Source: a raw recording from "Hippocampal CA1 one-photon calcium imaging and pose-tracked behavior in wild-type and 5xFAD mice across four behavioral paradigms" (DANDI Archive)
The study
A collection of miniscope recordings from freely moving mice in open fields and a contextual fear task, made for asking how CA1 cells represent place, movement, objects and context across days, genotypes and drug treatments.

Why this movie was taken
It is one recording of many, not chosen for its content. Wild-type female F28, 11 months, is back in the chamber where it got a footshock then saline (control) 7 days earlier; it first explored the chamber a week before that. No shock or injection today. GCaMP6s in dorsal CA1, seen through a GRIN lens, brightens as calcium rises. Left: fluorescence, fixed contrast. Right: local dF/F above each pixel's 30th percentile in the clip, diffuse background removed, black 0 to white +57.3%; field-wide changes show only on the left. Pixels 2.5 µm. The 59.43 s clip starts 102 s into the session; 178 frames, each averaging 10 raw frames (about 0.34 s), so faster changes are blurred; rigid motion correction. The animal is not shown. Scored freezing (s): 2.1-3.2, 4.7-6.0, 10.4-11.4, 11.7-13.3, 15.2-16.2, 18.4-19.8, 23.5-26.9, 27.6-28.6, 29.9-31.5, 31.9-35.3, 36.1-40.0, 40.8-42.5, 42.8-44.8.

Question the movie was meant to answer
Which CA1 cells are active, where and when, and does activity relate to freezing or movement?

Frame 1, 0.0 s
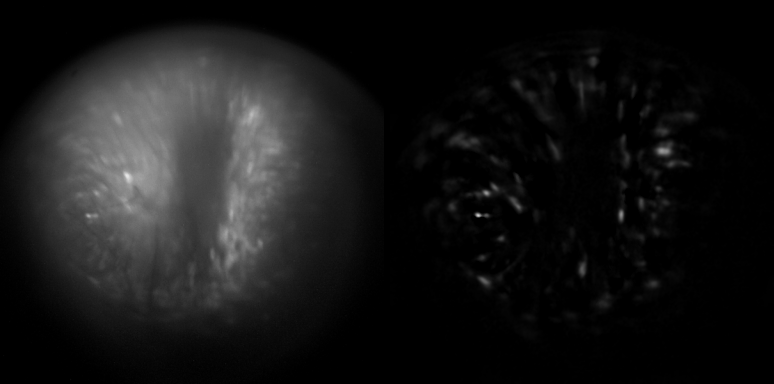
Pyramidal cells of dorsal CA1 are the likely main source of this signal, packed in a thin layer that receives CA3 and entorhinal input. When one fires, especially in a burst, calcium enters through voltage-gated channels and binds GCaMP6s, which brightens and then fades over a second or more, so each glow outlasts the spikes behind it. In other work, sparse sets of these cells encode place and context, and reactivation of cells engaged during learning supports fear recall. Here the mouse is back where it was shocked a week ago, with no new shock, so the test is whether activity differs between freezing and movement.

At this moment, about two seconds before the first scored freezing bout, the network is sparsely active. A few compact sources, probably somata, are well above their own baselines: a close pair on one side of the dark central band, and others along and beyond its opposite edge. Many more are only slightly raised. Some cells bright in raw fluorescence barely stand out in dF/F, suggesting high resting signal rather than a current transient. The band, probably a vessel shadow or tissue fold, is nearly silent. Stretched profiles may partly reflect lens aberration, so they cannot be read as dendrites.

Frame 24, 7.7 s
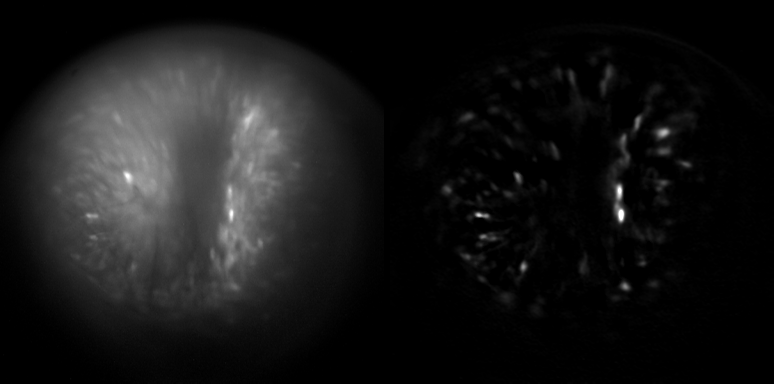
Different small sets of CA1 cells take turns being active, with no field-wide switch at either freezing bout (2.1-3.2 and 4.7-6.0 s). The clearest event is in two neighbouring sources, probably somata, on the edge of the dark band. The upper one rises steeply between 0.3 and 1.3 s and the lower one between 1.3 and 2.0 s, just before the first freeze. Both fade through 6.4 s, then repeat the same order while the mouse is not freezing: the upper climbs from 6.7 s and the lower from about 7.4 s, still rising at 7.7 s. The repeated lag of about half a second suggests shared or chained input, and light spreading from one onto the other would give no lag. The slow fade spans freezing and non-freezing, as GCaMP6s decay or continued weak firing would produce, so glow during a freeze need not mean spikes then.

Across the band, a cell with high resting signal has a transient near 4.0 s and then dims, so its brightness is not only baseline. Beyond the near edge, another source strengthens by 5.0-6.4 s. The winding strand at 7.7 s could be a neuronal process, but vessel change or residual brain motion is equally plausible.

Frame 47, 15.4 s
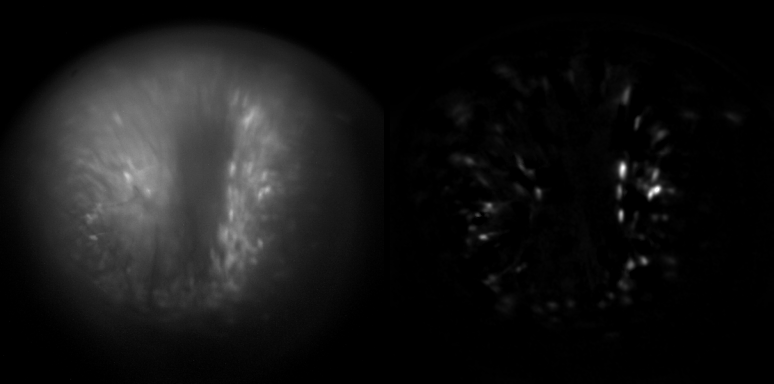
CA1 recruits several cells almost together from 9.7 s, about 0.7 s before the third freezing bout (10.4-11.4 s) is scored. A third source on the same band edge starts rising then, and so do a cell deeper in the field and others lower down. The upper member of the earlier pair brightens again in step, while the lower one does not, so the two can be driven separately. The third source peaks near 11.4 s, then fades slowly through 15.4 s, across freezing and movement alike. Its quick rise and slow fall fit a burst followed by GCaMP6s decay. The deeper cell instead fades after 10.4 s, a neighbour switches on at 12.1-12.8 s, within the fourth bout, and the first flares again at 15.4 s, just after the fifth begins, suggesting separate bursts.

The joint onset precedes the freeze by less than a second, so place, posture or slowing could explain it as well as fear.

Across the band, the high-baseline cell dims further. A forked thread appears nearby at 12.8-14.1 s and weakens by 15.4 s, perhaps a dendrite, though a shifting vessel edge is possible. The earlier winding strand vanishes by 10.4 s while the pair stays bright, so it is probably not simply their process.

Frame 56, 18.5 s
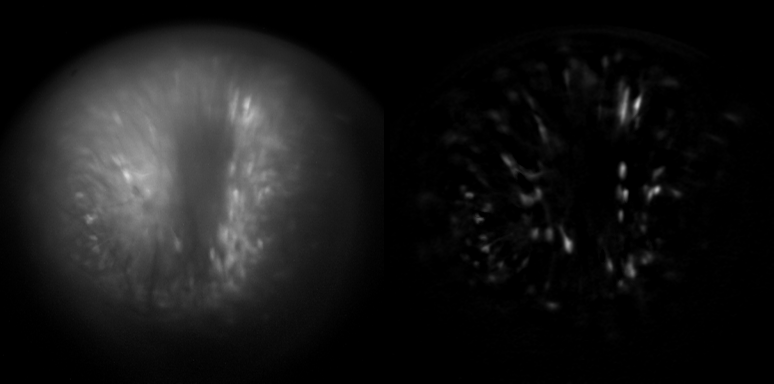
CA1 recruits a broader set of sources across the dark band just before and at the start of the sixth freezing bout (18.4-19.8 s). Faint strands appear there at 17.5 s, while the mouse is not freezing. By 17.8-18.1 s a teardrop-shaped source with a tapering process, two round neighbours and a curved source have risen, and by 18.5 s a winding thread joins them. The teardrop, also visible in raw fluorescence, could be a soma with its proximal dendrite filling with calcium during a burst. Shared input as the mouse slows could recruit such a group. But diffuse fluorescence also climbs by about 5% from 16.8 to 18.5 s, and so many elongated shapes emerging at once could reflect a focus shift or tissue deformation that rigid correction cannot remove, although the near-edge somata hold their positions.

On that near edge, a cell toward one end of the band peaks around 16.1 s as the previous freeze ends, and a partner brightens beside it by 17.8 s. Another source joins the row at 16.1 s. The earlier pair, the third source and the deeper group dim by 18.5 s, consistent with GCaMP6s decay.

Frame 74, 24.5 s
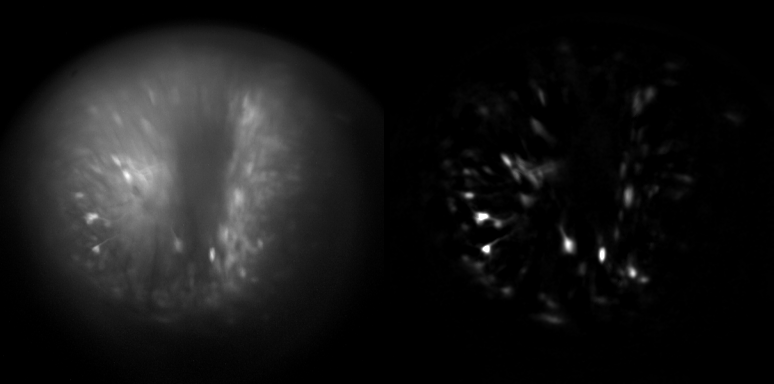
Activity shifts toward strongly active cells across the dark band, while the near-edge row mostly fades. From 18.5 s, as the sixth freeze begins, a source beside the high-baseline cell brightens together with its curved strand, as does an outlying cell with fine processes pointing toward the band; both are strong by 19.5 s. Both stand out in raw fluorescence too, making bursts more likely than focus shift alone. The outlying cell's processes fade by 21.5 s while its body stays bright, then one reappears at 24.5 s as the body strengthens. In cortical neurons, GCaMP6s transients fall faster in dendrites than in somata (PMC6974354), so this probably reflects a second burst.

A neighbouring cell switches on by 21.5 s, during movement. The teardrop dims, then rises to a peak near 23.5 s, as the long freeze begins; its blurred shape at 22.5 s suggests some motion. A near-edge cell lights up abruptly at 23.8-24.2 s, within that freeze. Onsets thus fall in both states, with no common freezing switch.

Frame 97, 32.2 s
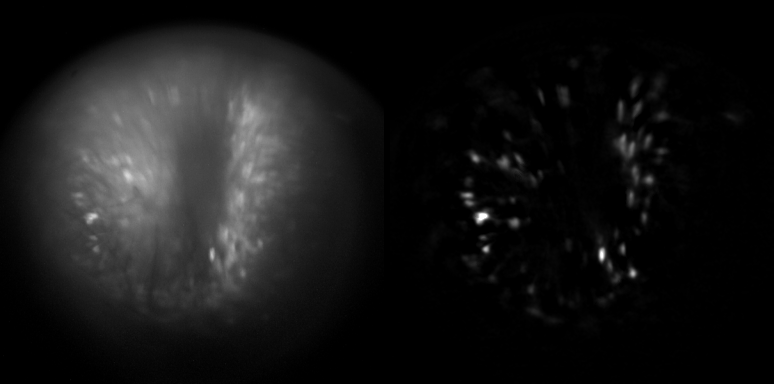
CA1 quietens during the long freeze, then recruits near-edge cells in near-synchronous steps. Diffuse fluorescence falls about 6% from 23.5 to 26.9 s and active sources thin out. At 28.2 s, within the next short freeze, several sources on both sides rise within one or two frames and diffuse fluorescence recovers. The new near-edge sources, probably somata, remain raised during movement at 29.5 s, and more neighbours join by 30.9-32.2 s, within two later freezes. Shared input could recruit them, though slight tissue shift may contribute, because some shapes blur and split.

The cell that lit up around 24 s fades over about six seconds to near baseline, then flares again by 32.2 s, just after a freeze begins. This abrupt rise probably marks a new burst, following slow GCaMP6s decay or waning firing. The teardrop cell dims steadily and is almost gone by 30.9 s, its process vanishing before its body, as a dendrite clearing calcium faster would.

The cell that switched on at 21.5 s beside the outlying one stays high, brightening again near 28 and 30 s, which suggests repeated firing. A round source at the end of its strand strengthens by 30.9 s, so that strand may include a second cell. The source beside the high-baseline cell declines instead.

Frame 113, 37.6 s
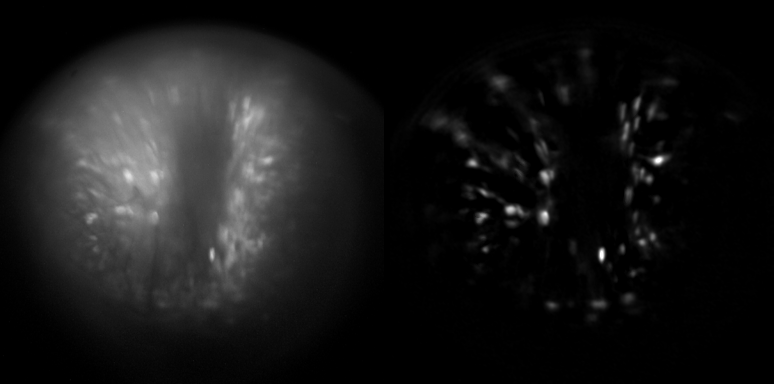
CA1 recruits two successive cell groups, one within a freezing bout and one around the start of the next. By 33.2 s, a round source deep in the near-edge row switches on, probably a soma firing a burst, then fades by 37.6 s. Its neighbour, with a short process, climbs by 34.2 s and stays bright, suggesting continued firing. A cell toward the upper end of the row peaks near 34.2 s and dims, all while the mouse is mostly still.

Across the band, a previously silent soma lights up between 35.9 and 36.6 s, straddling the 36.1 s freeze onset, with a second source above it. Both are visible in raw fluorescence. At the row's lower end, the cell that had flared at 32.2 s fires again at 36.9 s, inside this freeze. Fine lines leaving the new soma weaken after 37.3 s while its body stays bright, as dendrites clearing calcium would. Sources at the field's lower margin rise too, and another beside the round source follows by 37.6 s. Near-edge cells hold position, arguing against a simple shift. The long-bright cell fades during the freeze, so stillness does not sustain every active cell.

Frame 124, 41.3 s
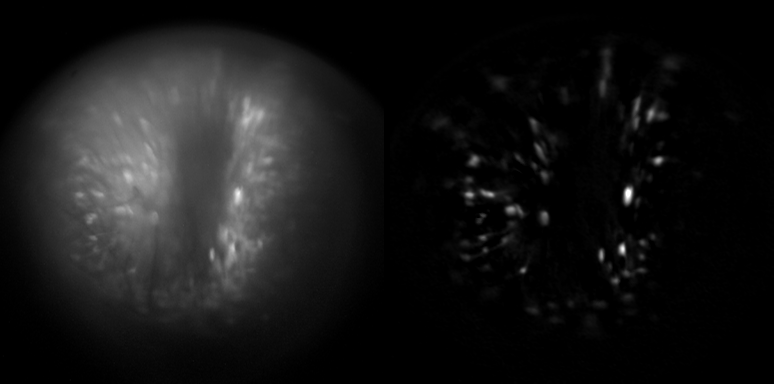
CA1 recruits another strongly active cell well inside the long freeze, not at either of its edges. On the near edge, a soma that is only faint at 38.3 s brightens sharply by 38.9 s and peaks around 39.6-40.0 s, clearly visible in raw fluorescence too. This fast rise probably reflects a burst. It stays bright through the brief movement from 40.0 s and into the next freeze, so decaying GCaMP6s or continued firing carries its signal across both transitions.

Cells recruited earlier wind down on their own schedules. The soma across the band and the source above it fade gradually, as does the near-edge cell with a short process. The cell at the row's lower end, which fired again at 36.9 s, declines steadily from 37.6 s, as GCaMP6s decay would produce; a separate neighbour switches on by 41.3 s, just after the 40.8 s freeze onset. Across the band, an elongated source peaks near 39.6-40.0 s.

Several fine strands appear together at 41.3 s, more suggestive of slight tissue or focus shift than of coordinated dendritic firing.

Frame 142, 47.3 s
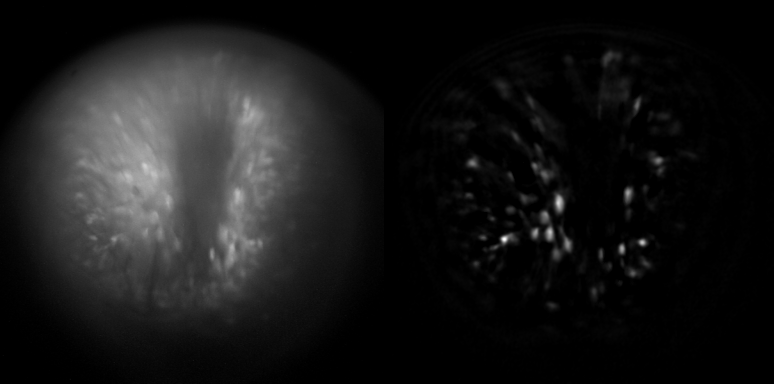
CA1 recruits cells through the last scored freezes, then starts a field-wide rise once the mouse is moving again. In the near-edge row, the cell that switched on at 41.3 s peaks by 42.3 s and fades slowly. At 43.3-43.6 s, half a second into the final freeze, sources on both sides rise nearly together, among them a near-edge neighbour and, across the band, a source with branching processes that decays and then rises again at 47.0 s. The large bright soma dims steadily across freezing and movement, as GCaMP6s decay or waning firing would produce.

From about 46 s, as the body-motion index jumps from about 50 to more than 300, diffuse fluorescence climbs over the whole field, reaching about 10% above its level in the last freezes by 47.3 s, even between visible sources. Firing of many out-of-focus cells and their processes would do this, but movement-linked optical or blood-flow changes could too. Within that rise a tight cluster of previously dim sources brightens along the far edge, also visible in raw fluorescence. Shared input during movement could recruit them. New strands and faint arcs at the lens margin suggest some focus shift, although near-edge cells hold position.

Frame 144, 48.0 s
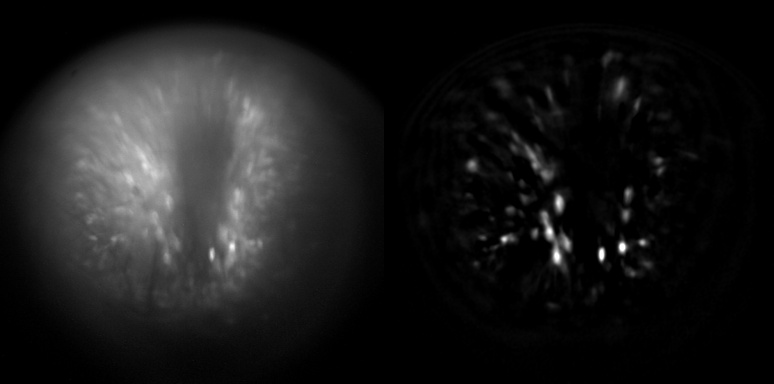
CA1 recruits strongly active cells on both sides of the dark band while diffuse fluorescence climbs across the whole field, to about 17% above its level in the last freezes, as the mouse moves. The area of strongly raised signal roughly doubles within 0.7 s. On the near edge, one faint soma becomes among the brightest in the field in that time; it is the cell that fired repeatedly during earlier freezes. Its neighbour climbs in parallel. Both stand out in raw fluorescence, and their rise suggests bursts or several spikes loading GCaMP6s. The large soma further up the row keeps dimming as the source below it rises.

In the far-edge cluster, the dimmest member brightens steeply and its neighbour strengthens, while another beside them fades and the branching cell weakens. Such opposite changes favour real, cell-specific activity on top of the diffuse rise, which alone would lift every source. Shared input tied to movement or place could drive both sides, but position is unknown. The hazy streaks further up the far edge and fine lines around the brightest cluster cell could be processes, out-of-focus cells or residual tissue motion.

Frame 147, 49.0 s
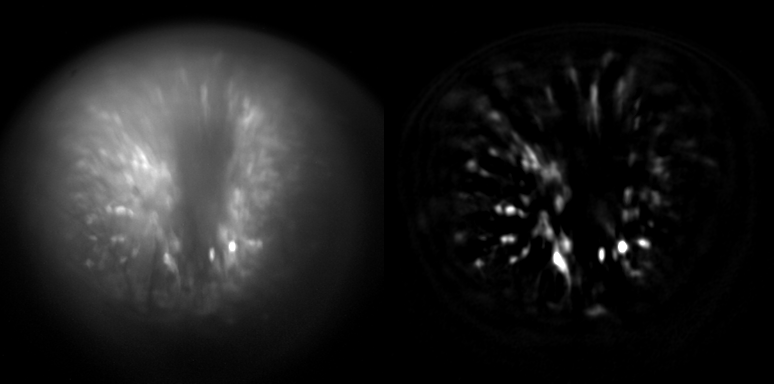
CA1 activity broadens further as the mouse moves most strongly, about four seconds after the last scored bout. Diffuse fluorescence climbs to about 26% above its level in the last freezes, over every part of the field, so many individual sources now sit on a shared rise. On the near edge, the neighbour of the soma that had just lit up becomes the brightest there in raw fluorescence too, so it is probably still firing. A cell on its outer side rises alongside it, while its earlier partner levels off and the two sources further up the row fade.

Across the band, a group deeper in the cell field switches on by 48.7 s and is clear in raw fluorescence. Its brightest member was also active around 37.6 s, inside a freeze, so the same cell is recruited in both states. The brightest cluster cell strengthens together with a tapering extension, perhaps its proximal dendrite, while the soma above it dims. Shared input during movement could recruit these cells.

However, a neighbouring source turns into a fork, and parallel streaks appear at the band's upper end by 48.7 s. Focus shift or tissue deformation may therefore accompany the real activity, so not every new shape is a firing cell.

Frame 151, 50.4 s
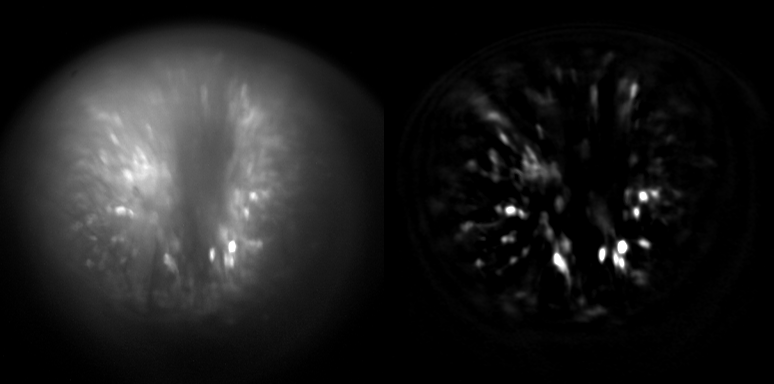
CA1 keeps adding active cells along the near-edge row while the mouse is still not freezing, more than five seconds after the last scored bout. Diffuse fluorescence has stopped climbing and holds about 26% above its level in the last freezes, so these additions are not simply a further general brightening. Further up the row, just outside the two sources that had been fading, two compact sources, probably somata, start rising at 49.0 s, climb steeply by 49.7 s with a weaker neighbour, then stay bright. By 50.0-50.4 s another pair rises just beneath the brightest soma. Both groups stand out in raw fluorescence, so new bursts loading GCaMP6s are likely. Shared input could drive each group, although scattered light may exaggerate how closely neighbours match.

The brightest soma stays high, while the cell on its outer side dims slightly. Across the band, the cluster cell's tapering extension fades before its body, as a dendrite clearing calcium would. The fork also weakens. A thin curved strand and a faint ring appear there by 50.0 s; they could be processes or vessel edges exposed by slight tissue shift, so they are weak evidence of firing.

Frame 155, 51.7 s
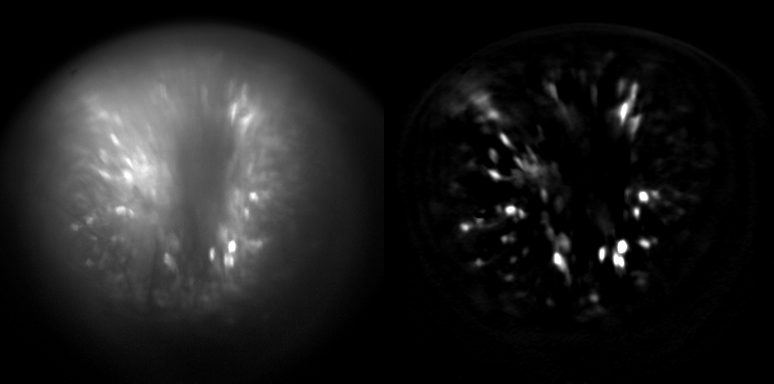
CA1 recruits cells at the band's upper end and deeper across it while already active cells hold their signal, nearly seven seconds after the last scored freeze. At the upper near edge, an elongated source jumps at 51.4 s and climbs further by 51.7 s with a neighbour beside it, clear in raw fluorescence too. So steep a rise suggests a burst, but the lens-margin arc brightens at the same moment, so focus shift or tissue deformation may contribute.

Across the band, a spindle-shaped source rises by 50.7 s and stays bright, and another with a thin extension climbs steadily from 51.0 s. A compact source at the outer end of the curved strand also brightens by 51.0 s, making the strand more likely a neuronal process than the earlier note allowed, though the link is unproven. The ring blurs into a smudge.

The brightest soma and the pair beneath it stay high, probably through continued firing or slow GCaMP6s decay.

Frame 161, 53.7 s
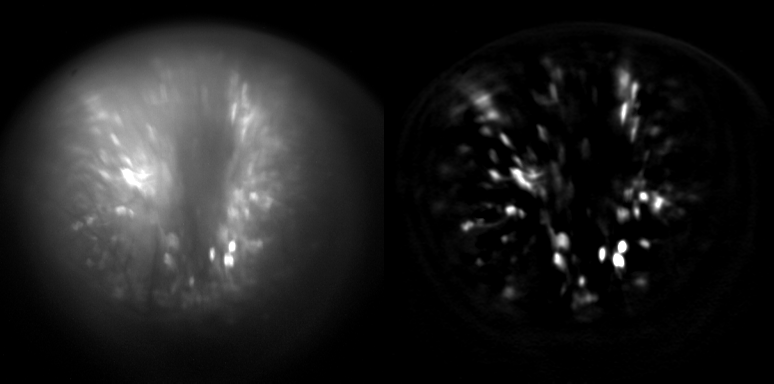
CA1 recruits cells in sequence on both sides of the dark band, seven to nine seconds after the last scored bout, and its overall signal reaches the highest level of the recording so far. Diffuse fluorescence climbs again, to about 30% above its level in the last freezes by 53.7 s, while the area of strongly raised signal grows to more than five times its usual earlier extent. Across the band, a source in the brightest resting region rises by 52.4 s, climbs steeply by 52.7 s and stays high, also in raw fluorescence, so a burst or continued firing is likely. The curved strand beside it appears with it and may be its process.

Lower on that edge, a round soma and a process leading up from it brighten together by 52.4 s; the process then fades while the body stays bright, as a dendrite clearing calcium would.

On the near edge, a source midway along the row emerges by 53.1 s and an outer neighbour lights up at 53.4-53.7 s. Lower down, the brightest soma dims slightly as one beneath it strengthens, opposite changes that favour cell-specific firing.

At the upper near edge, the elongated source thins as a hazy patch appears above it, so tissue shift may contribute there.

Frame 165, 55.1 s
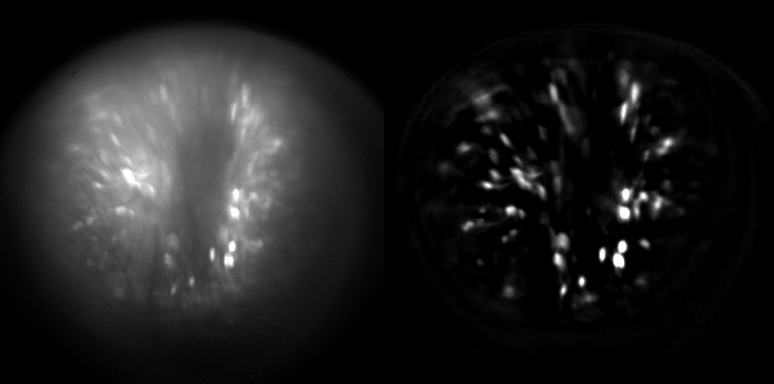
CA1 drives two neighbouring near-edge cells to strong activity, staggered at first and then in step, nine to ten seconds after the last scored bout. Midway along the row, the lower source, already raised since 53.1 s, leads; the upper one starts at about 53.7 s, and both then climb steeply through 54.7 s, becoming among the brightest in the field by 55.1 s, also in raw fluorescence. That suggests bursts driven by shared input, perhaps tied to place or movement. The lower cell's earlier start shows it was not merely receiving light from the upper one, although scattered light may exaggerate their later match. Their outer neighbours, lit earlier, dim over the same interval, and diffuse fluorescence eases slightly, which favours cell-specific firing over a focus shift.

Farther out, another group strengthens from 54.1 s. Across the band, the source in the brightest resting region declines slightly and its strand fades first, as a process clearing calcium would. A small source near the band's lower end switches on by 54.7 s.

High on the far edge, an elongated source brightens as a hazy streak extends into the band. It could be a dendrite, but the diffuse halo makes tissue shift or out-of-focus light plausible.

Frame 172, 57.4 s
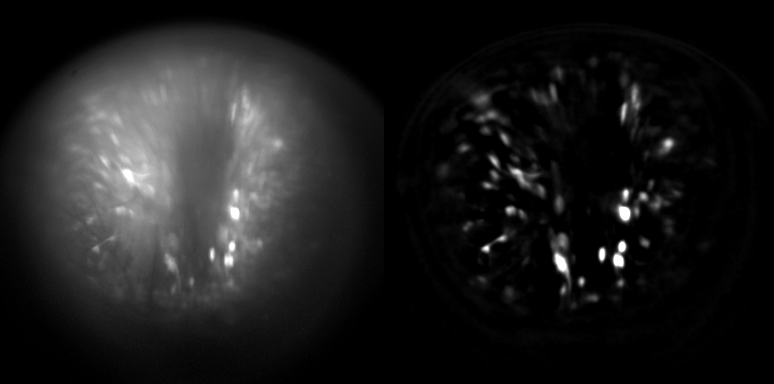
CA1 adds strong activity across the dark band while the near-edge pair falls out of step, ten to thirteen seconds after the last scored freeze. Near the band's lower end, an elongated source climbs steeply by 56.4 s and keeps rising through 57.4 s, with a thin tail extending from it, while the rounder source just above barely changes. Deeper in that field, a small soma and a straight strand pointing toward the band emerge by 56.4 s and strengthen together, clear in raw fluorescence too. This soma is the outlying cell that fired during the freezes of 18.5-24.5 s, so the same cell is active in both states. The strand may be its dendrite, loaded by the burst, but its far end lies at the source with branching processes seen from 43.3 s, so a second cell may contribute.

Midway along the near edge, the upper cell of the pair dims steadily after 55.4 s while the lower one stays bright. Their separation shows that scattered light does not simply copy one cell's signal onto the other: input may have recruited both, but only one probably kept firing.

The hazy streak high on the far edge fades by 56.4 s along with its elongated source, leaving its origin unresolved.

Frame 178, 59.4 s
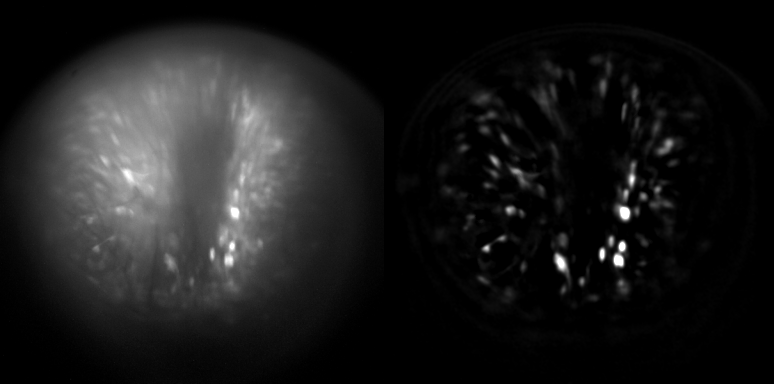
CA1 adds two more near-edge cells in sequence, still outside freezing and up to about 14.6 seconds after the last scored bout. A previously dim source, probably a soma, switches on by 58.1 s among the three bright cells low in the row, peaks by 58.4-58.8 s and eases slightly. Its neighbours keep their own levels, so the rise is probably a brief burst of its own. Just above the midway pair, an elongated source emerges at 58.4 s and climbs through 59.4 s, visible in raw fluorescence too, while the pair's upper cell continues to dim and the lower one stays bright.

Across the band, the small soma dims slowly and its straight process faster, consistent with a thin dendrite clearing calcium first. Curved lines around them and a hazy fan high on the far edge suggest slight tissue or focus shift there.

Over the clip, activity passes among small groups in both states, with no common freezing switch. Yet once sustained movement follows the last freeze, the whole field brightens, and it is still about 21% above its level in the last freezes at the end. Without position data, place and movement cannot be separated.

